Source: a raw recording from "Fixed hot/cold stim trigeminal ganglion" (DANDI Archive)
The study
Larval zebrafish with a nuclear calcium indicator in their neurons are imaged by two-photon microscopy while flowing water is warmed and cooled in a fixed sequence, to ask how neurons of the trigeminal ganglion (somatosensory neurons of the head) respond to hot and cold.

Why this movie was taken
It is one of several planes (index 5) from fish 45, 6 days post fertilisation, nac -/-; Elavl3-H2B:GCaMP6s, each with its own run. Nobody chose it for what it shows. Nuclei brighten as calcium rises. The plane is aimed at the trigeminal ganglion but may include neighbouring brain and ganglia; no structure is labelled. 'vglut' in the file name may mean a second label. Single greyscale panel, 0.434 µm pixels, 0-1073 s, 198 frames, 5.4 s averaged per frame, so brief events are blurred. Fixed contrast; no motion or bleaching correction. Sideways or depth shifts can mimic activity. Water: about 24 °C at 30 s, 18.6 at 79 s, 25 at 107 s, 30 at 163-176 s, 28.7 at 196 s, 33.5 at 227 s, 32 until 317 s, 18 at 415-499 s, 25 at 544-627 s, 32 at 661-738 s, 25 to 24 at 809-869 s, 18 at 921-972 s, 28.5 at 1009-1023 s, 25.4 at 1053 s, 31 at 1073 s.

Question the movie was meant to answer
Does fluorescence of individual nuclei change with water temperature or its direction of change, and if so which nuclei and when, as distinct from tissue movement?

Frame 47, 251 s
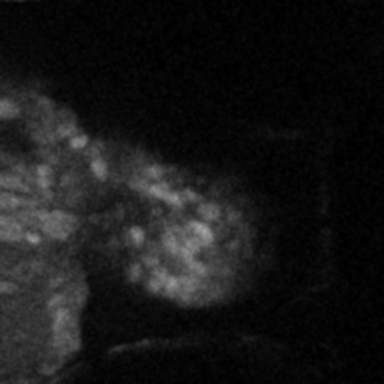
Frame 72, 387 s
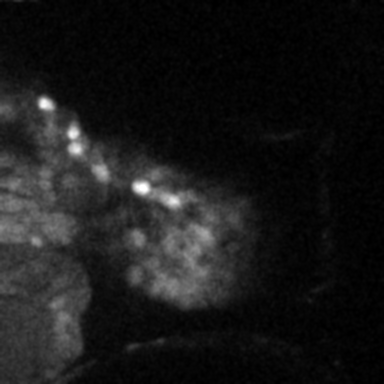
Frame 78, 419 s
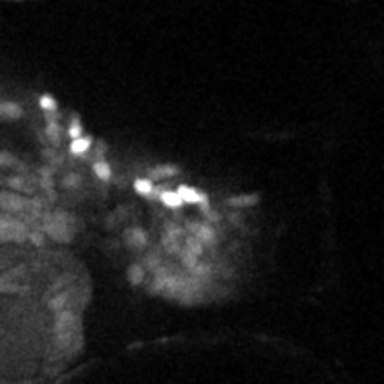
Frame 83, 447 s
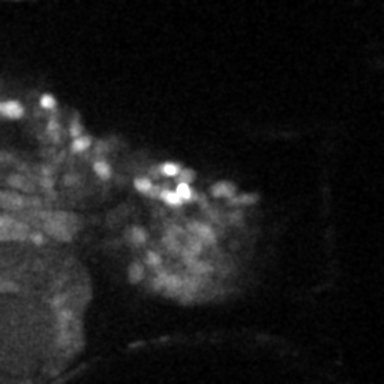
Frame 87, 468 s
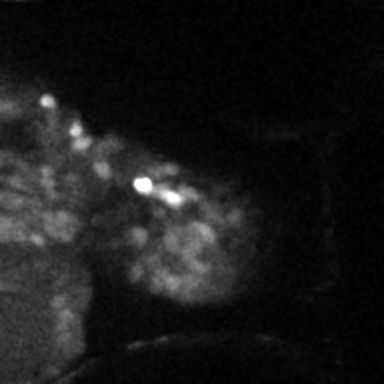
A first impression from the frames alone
One margin position flares three times, out of step with its cold-responsive neighbours. Seen: the round nucleus that flares during warming at about 207-212 s, the one that surges at 496-517 s, and the one that surges at 948-953 s lie at the same place relative to the bridge nucleus and the rounded reference nucleus. The notes treat them as separate. That gap stays dim at 387-425 s, while the nuclei on both sides are among the brightest cells in view. Inference: one neuron may sit within the cold-responsive row but fire late in cold holds and also during warming. That would make it neither a cooling cell nor a tonic cold cell; it could be broadly tuned, polymodal or slowly spontaneous. Alternatively, two cells at slightly different depths share the position.

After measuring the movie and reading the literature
A cold-responsive nucleus that also flares briefly outside cold
One nucleus in a row of cold-responsive cells in a zebrafish larva's head lights up unusually late in one cold period but together with its neighbours in another, and flares briefly in one of six warmings and once early in cooling, most likely as an irregular cold-driven neuron.

First, what could not be tested: the same cell in a repeated run or a z-stack, and whether touch or movement evokes the brief flares. These would be needed to settle one cell against two, and any cause.

Along the outer edge of the lateral cell group is a row of nuclei that brighten when water cools. The first reader proposed that one place flares three times, out of step with its neighbours, and so is neither a cooling cell nor a steady cold cell.

The place is real. After alignment, flares at 207-212, 496-518 and 921-970 s share a centre within about 4 pixels, and a fourth at 349 s, missed before, does too. Frames with matching surrounding tissue stay near baseline, so a depth shift is unlikely. The 212 s flare does coincide with high tissue movement (80th-94th percentile), unlike the others.

The claimed mismatch holds in 1 of 2 large surges. In the second cold period the nucleus half-rises at 496 s, 80 s into the hold, after neighbours at 370-425 s. In the third it climbs with them, half-rising at 937 s against 915-931 s and correlating 0.85 with the inner one. This meets part of the first reader's own refutation test. Both surges occur near 18 °C and fade on rewarming, which argues for a cold-driven cell.

Late onset is uncommon: 1 of 71 cold-responsive nuclei across five movies, this one, under one selection; a looser selection finds more. Because the nucleus was picked for being odd, this does not define a class. Later bouts, though, are common next to it: four neighbours show second bouts in the same hold, and one of these is silent in the third cold.

Warm sensitivity is not supported: a fresh flare in 1 of 6 warming ramps and another in cooling. Across movies 11 of 55 brief flares fall in warming, as 24 of 120 frames would predict. They are seen in 28 of 74 cold-responsive and 24 of 221 other nuclei, a biased comparison because of brightness and one strongly moving movie; the detector also misses the 349 s flare.

Could the movie's making produce this? Averaging over 5.4 s hides spikes and bursts, and fixed contrast saturates the surges, so their heights are unreliable. Neither would create flares at one place. A single thick optical plane could merge two cells.

Seen: place, times and relation to neighbours. Inferred: one irregular cold-driven neuron (about 65%). The nearest paper opened, PMC4591370, describes irregular and bursting steady-cold activity in mouse cold endings; what is left as new is one zebrafish nucleus with variable onset.

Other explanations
(1) Two overlapping nuclei at different depths, one giving the brief flares or the late surge: about 17%. For: thick optical section; the 207 s spot is smaller and about 2 px higher; the two cold epochs differ. Against: by 212 s, and at 349, 496 and 948 s, centre and size agree. No z-stack, so not excluded.
(2) Warm-driven or heat-and-cold neuron: about 6%. For: flare in the 196-227 s ramp; a z4 nucleus at (172,183) and the upper nucleus in z5 both flare at 141 s, soon after warming starts, in separate runs. Against: 5 of 6 warming ramps give no fresh flare; the fourth flare is in cooling; no warming enrichment over movies.
(3) Touch, flow or the fish's own movement drives the brief flares: about 8%. For: high tissue movement at 207-218 s, and another nucleus lights at frame 42. Against: ordinary movement at 349 s.
(4) Depth or sideways shift, or spill from neighbours, making the flares: about 4%. Against: depth-matched frames stay at baseline, neighbours are dim at 212 and 349 s. Spill may explain the small gap signal at 365-485 s.

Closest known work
Nearest: PMC4591370 (opened, passages), mouse corneal cold nerve endings, model with recordings. Same: cold endings combine a response to cooling with irregular tonic or bursting activity at steady cold, and fall silent on warming. Differs: mouse endings, spikes on a much faster scale. Left as new: only this single zebrafish nucleus whose onset differs between two cold epochs, with brief flares outside cold.
PMC10572325 (opened, passages), fly-larva cold neurons: non-periodic bursts, some persisting at steady cold or sporadic in slow cooling. Differs: insect, faster, bursts mostly early.
PMC11058805 (opened, passages), mouse dorsal root ganglion imaging: 9.1% of cells respond to heat and cold, 24.0% to heat, cold and touch. Bears on the polymodal rival; other animal, ganglion and stimuli.
PMC7272120 (opened, passages), mouse cool-driven fibres with ongoing activity that warming lowers. Does not show them firing in warming.
PMC12151342 (opened, passages), zebrafish temperature and behaviour, mixed-selectivity brain neurons; no trigeminal recording in the passages seen.

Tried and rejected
Scripts that failed on an argument and on syntax were rerun. Free-position fits drifted onto bright neighbours and saturated pixels, so fixed-position unmixing and aligned difference images were used. A warm-period transient count without depth matching was dropped. The depth-matched detectors find the 212 s flare but miss the clear 349 s flare, so counts are lower bounds; a check gave 11 of 52 events in warming and a check, with altered peak rules, 11 of 55. Fish 48 contributes 32 of the 55 events and moves most (shift SD 5.5 px); without it 5 of 23 fall in warming. Matching the nucleus into z4 was not secure: (158,191) there responds at an ordinary 403 s.

